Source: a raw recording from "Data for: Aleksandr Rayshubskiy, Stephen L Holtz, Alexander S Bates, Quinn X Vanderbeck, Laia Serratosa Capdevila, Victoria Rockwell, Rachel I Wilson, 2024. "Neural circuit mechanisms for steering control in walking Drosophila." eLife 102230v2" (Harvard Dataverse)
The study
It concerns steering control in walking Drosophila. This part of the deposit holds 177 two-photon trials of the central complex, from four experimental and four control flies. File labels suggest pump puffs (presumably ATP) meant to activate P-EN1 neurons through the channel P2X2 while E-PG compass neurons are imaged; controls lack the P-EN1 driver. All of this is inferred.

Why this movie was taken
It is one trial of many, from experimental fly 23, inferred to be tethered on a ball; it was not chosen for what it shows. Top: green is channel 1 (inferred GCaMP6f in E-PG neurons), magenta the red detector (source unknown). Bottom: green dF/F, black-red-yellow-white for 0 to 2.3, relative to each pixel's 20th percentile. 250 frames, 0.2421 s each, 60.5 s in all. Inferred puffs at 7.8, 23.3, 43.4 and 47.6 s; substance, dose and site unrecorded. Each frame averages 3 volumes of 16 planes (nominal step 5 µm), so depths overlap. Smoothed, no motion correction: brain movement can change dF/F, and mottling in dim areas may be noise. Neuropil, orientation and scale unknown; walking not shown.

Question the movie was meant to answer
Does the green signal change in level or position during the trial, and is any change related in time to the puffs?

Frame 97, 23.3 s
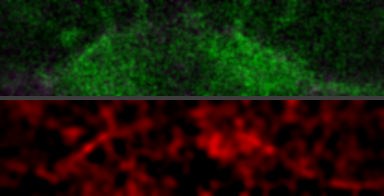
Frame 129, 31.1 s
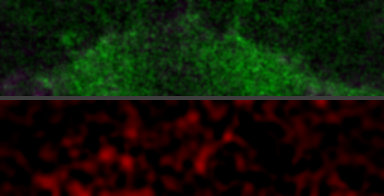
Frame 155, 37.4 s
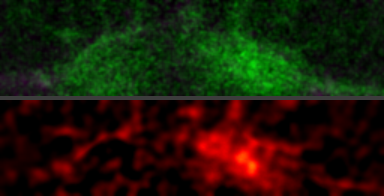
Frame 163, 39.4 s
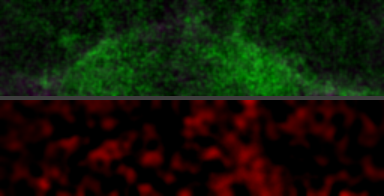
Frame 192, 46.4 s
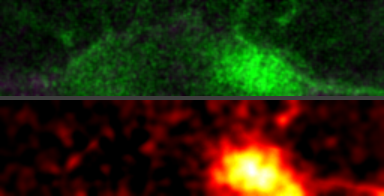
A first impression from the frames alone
Three puffs send E-PG activity to one fixed place from three different starting states. Seen: within about half a second of the second, third and fourth inferred puffs, the same lower-edge site lights (24.1, 44.7, 48.1-48.4 s) while the usual territory falls or stays dark. The starting state was a fading bump, weak opposite activity, then a full bump. Known from other work: P-EN cells push the bump by an offset, so a pure push should end in a place that depends on the start. Inference: the puffed P-EN1 cells pin the bump at a sector set by puff location, acting more like an anchor than a step. The earlier notes report the same site in other experimental trials and no such step in two controls.

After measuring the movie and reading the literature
Puffs send the fly's compass to one spot
In 11 of 12 puffs checked in two flies, briefly activating a small group of turning neurons moved the fly's internal compass signal to about the same part of its ring, as the authors of these recordings already report in their Methods.

First, what could not be shown. The proposed cause, a fixed set of P-EN1 cells chosen by pipette position, needs the pipette moved within one fly, and that cannot be tested here. Taken alone with all four of its puffs, this movie also fails a search that does not choose the site beforehand (p=0.176), because its first puff behaves differently.

What is seen is the E-PG compass bump in the ellipsoid body. After the puffs at 23.3, 43.4 and 47.6 s, activity appears at the lower middle of the field within half a second (1.5-1.8 dF/F), while the right-hand territory is at or below baseline. Starts were a fading bump, almost none, and a strong bump. After the puff at 7.8 s the bump instead brightened and swept over the top of the ring, to about 61 deg.

In two more movies, one from the same fly and one from another, all eight puffs light the lower middle, and the site-free search finds it (p=0.004 and 0.008). So 11 of 12 puffs, in two flies, land alike. Landing angles cluster (0.85) far more than starts (0.18) or step sizes (0.13). Among the seven puffs with a clear starting bump, six land alike. Two controls and one no-puff trial show no such step, one control being too dim to count. The landing is brief: by about 3 s it has dispersed.

Could processing produce it? Planes and volumes are averaged and the lower ring is cut off, so fixity is overstated and z movement cannot be excluded; a crop-free mask raises the step resultant to 0.44. The excerpt omits the contrary first puff. My first motion test was insensitive to vertical shifts; a validated one finds at most 2 px. Red does rise at the site, with a slope like that of spontaneous bumps, so bleed-through is likely. A faint rise at upper right remains unexplained.

The nearest paper is the source itself, which I opened: "the bump tended to jump to the same location in every trial", and puffs were timed by hand for large jumps. That timing also means starting states were not random. What is left as new is a small count and one unexplained exception. The observation is real, the reading agrees with the authors, and the novelty is low.

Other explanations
(1) Fixed step from the starting bump: disfavoured, step resultant 0.13. But with a crop-free disc around the ring hole, step rises to 0.44 and starts to 0.42 against landing 0.87, so the margin depends on the mask. About 4%. (2) In-plane brain movement: at most 2 px by a validated match, too little for the rise. Movement in z cannot be excluded, as planes are averaged. About 2%. (3) Chance or spontaneous bumps: p=0.004-0.008 in two movies, but this movie alone gives 0.176 in the site-free search. Over all 12, under 1%. (4) Selection and cropping: authors timed puffs by hand for large jumps, so starts near the site are scarce; the cropped lower ring pulls angles together; 25% of non-puff windows also point within 30 deg of -77. This inflates the apparent fixity but does not make the puff-locked rise. (5) Dye in the light path: unlikely, red outside the neuropil hardly changes. Puff 1: a spontaneous sweep starting just before the puff, or a puff acting differently on a strong moving bump; undecided.

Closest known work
PMC12279373 (opened, the source paper): same experiment, and it states the same-location landing. What is left as new is a landing-against-start measurement on 12 puffs and one exception. PMC9286743 (opened in passages): says Kim et al. 2017 found that local optogenetic stimulation of head-direction cells makes the bump jump to a new position and persist; the compass cells themselves are driven, not P-EN. PMC5440168 (opened in passages): tests the P-EN to E-PG connection by activating P-ENs and imaging E-PGs in dissected brains, with no bump landing. Green et al. 2017 and 2019, whose procedure is followed, could not be opened; from memory, a lead only, they describe puffs moving the bump to a place predicted by the bridge site.

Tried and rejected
First registration: failed its own positive control for vertical shifts, so withdrawn and replaced. 'Red flat': withdrawn; bleed-through tested. Fixed step, chance, chosen ring centre, weak starts, later windows and a crop-free mask tested. Site-free search failed in the main movie alone, p=0.176. Green papers not reachable and not found by searches. fly17 trial 6 and fly19 trial 32 not opened (limit of five); moving pipette and behaviour not testable.

